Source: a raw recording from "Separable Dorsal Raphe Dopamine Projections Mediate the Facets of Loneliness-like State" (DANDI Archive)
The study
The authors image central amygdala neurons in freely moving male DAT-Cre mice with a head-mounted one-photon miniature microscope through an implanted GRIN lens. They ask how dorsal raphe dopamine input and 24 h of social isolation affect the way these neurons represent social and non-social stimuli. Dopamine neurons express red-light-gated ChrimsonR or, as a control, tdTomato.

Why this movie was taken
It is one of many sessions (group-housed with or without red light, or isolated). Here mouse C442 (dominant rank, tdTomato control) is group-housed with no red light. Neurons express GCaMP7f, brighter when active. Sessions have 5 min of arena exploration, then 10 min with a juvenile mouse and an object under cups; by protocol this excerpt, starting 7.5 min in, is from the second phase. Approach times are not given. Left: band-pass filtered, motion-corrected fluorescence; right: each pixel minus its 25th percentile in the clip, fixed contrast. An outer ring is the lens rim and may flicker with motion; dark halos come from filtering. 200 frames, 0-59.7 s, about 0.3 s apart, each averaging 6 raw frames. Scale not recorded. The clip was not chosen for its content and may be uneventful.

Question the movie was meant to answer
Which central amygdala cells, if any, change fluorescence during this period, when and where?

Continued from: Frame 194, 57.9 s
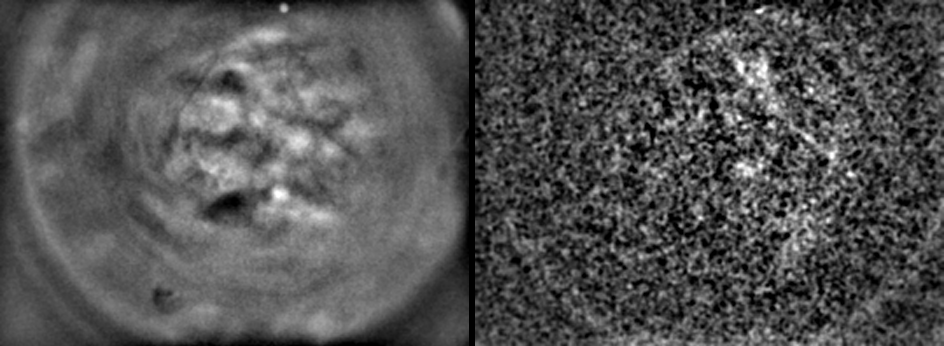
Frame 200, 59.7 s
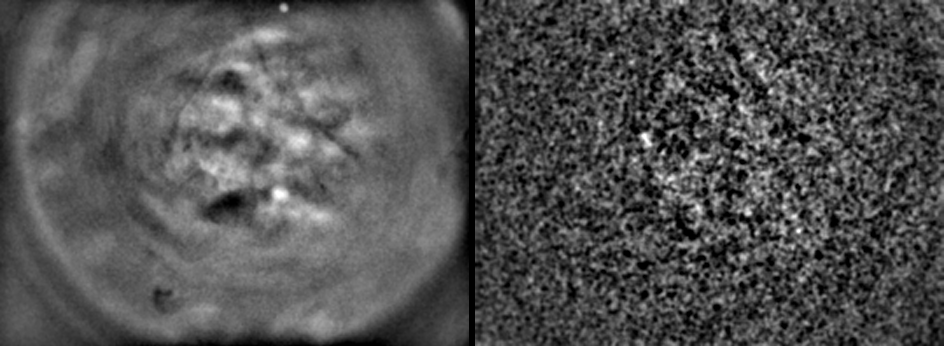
The deep source at the lower right edge of the labelled tissue stays raised and then fades, without settling whether neurons are active. Its soft patch holds near its peak to 58.8 s, weakens slightly at 59.1 s, and is at about half by 59.4 to 59.7 s, when the clip ends. Gradual loss would suit GCaMP7f. Yet the whole labelled tissue brightens slightly around 58.5 s, and the largest drop comes as the lens rim returns to baseline, so movement or focus probably contributes. The compact mid-tissue spot of 57.9 s loses its sharp outline by 58.2 s, but its site stays raised to 58.8 s and fades by 59.4 s, which keeps a weak neuronal reading open.

The diagonal vessel brightens with its swelling at 58.2 s, flickers, then turns dark along its upper length at 59.4 s and partly recovers by 59.7 s. Red cells probably refill it. A compact spot at 59.7 s lies at the lower end of the curved vessel, so vessel absorption is likelier than a neuron.

Over the minute, no single cell fires securely. The soft source beyond the diagonal vessel at 9.9 s is the cleanest rise and decay, and the mid-tissue spot of about 19 and 58 s the best single-cell candidate.

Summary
The central amygdala is a mostly GABAergic nucleus whose mutually inhibiting cell types help select defensive, appetitive and social responses. Spiking lets calcium into these neurons, and GCaMP7f brightens, then dims over about a second or longer. During this minute most of the population stayed near baseline.

A few weak changes could be neuronal. A soft source just beyond the diagonal vessel rose from about 9 s, peaked at 9.9 s and was gone by 12.3 s while the tissue was still. Its neighbour at the lower right edge was raised at 0 s, about half as bright by 3 s, and raised again at 57.3–59.1 s. A lower left source peaked at 13.8 s. Compact mid-tissue spots appeared at 18.9–19.5 s, again at 57.9 s, and, at another site, near 41 s.

The strongest changes lay along small vessels, which brightened and darkened throughout, mostly for under a second, probably as light-absorbing red cells gave way to plasma. Brain displacement raised paired edges and disturbed the lens rim, notably at 5.7–6.3 and 24.3–26.1 s, and in the opposite direction at 27–28.5 s, and mimicked active cells.

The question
The movie answers this only partly. No individual neuron changes fluorescence securely. In two other no-opsin control clips from the study (C442 isolated, C443 group-housed), many compact cells rise several times higher and often take one to six seconds to halve; nothing here looks like that. The best candidate is the soft source at 9.9 s, because it rises and decays without movement. The mid-tissue spot at about 19 s is the best single-cell candidate: about 3% above its surroundings, three frames long, independent of rim motion, with a weaker return at 57.9 s. The spot near 41 s and the soft mid-tissue patch at 55.5–56.1 s also do not follow the rim. The fade from 0 s, the 13.8 s rise and the 57.3–59.1 s rise are partly confounded by movement or tissue-wide brightening, and the 43–47 s episode is small. The 24.3 s patch is displacement and the 26.7 s spot lies on a vessel. Weak or sparse spiking could be missed. Without approach times, nothing can be tied to the juvenile or object.

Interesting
1. The two main vessels often change independently or oppositely (20.4, 43.8 s), though both are bright at 15.3 and 41.7 s, and the changes are centred on each vessel and follow movement poorly. This suggests red-cell content varies separately in each. Blood is known to absorb excitation and emitted light and to alter apparent fluorescence (PMC12119086), and brief capillary stalls occur in healthy awake mice (PMC12340613), though that work was in cortex. Confidence is moderate that absorption dominates, low on whether flow ever stalls. A plasma dye would separate flow from focus shifts.

2. The soft lower right signals at 0, 9.9 and 42.9 s are centred at different places, so they may be several neighbouring deep neurons or a patch of inputs rather than one recurring cell. Confidence is low. Two-photon imaging through the lens could resolve them; event detection across the session, with rim motion as a regressor and calcium-insensitive excitation as a control, would test it.

3. Few neurons fire visibly although, by protocol, a juvenile is available. The same mouse shows many active cells in its isolated session, so labelled neurons can be imaged in it, but the field looks different there. Here the cells may be out of focus, mutual inhibition might keep activity sparse, or the mouse may not be engaging; two clips cannot show an effect of isolation. Confidence in any one is low. Matching the fields between sessions and aligning the full recordings to tracked approaches would distinguish these.

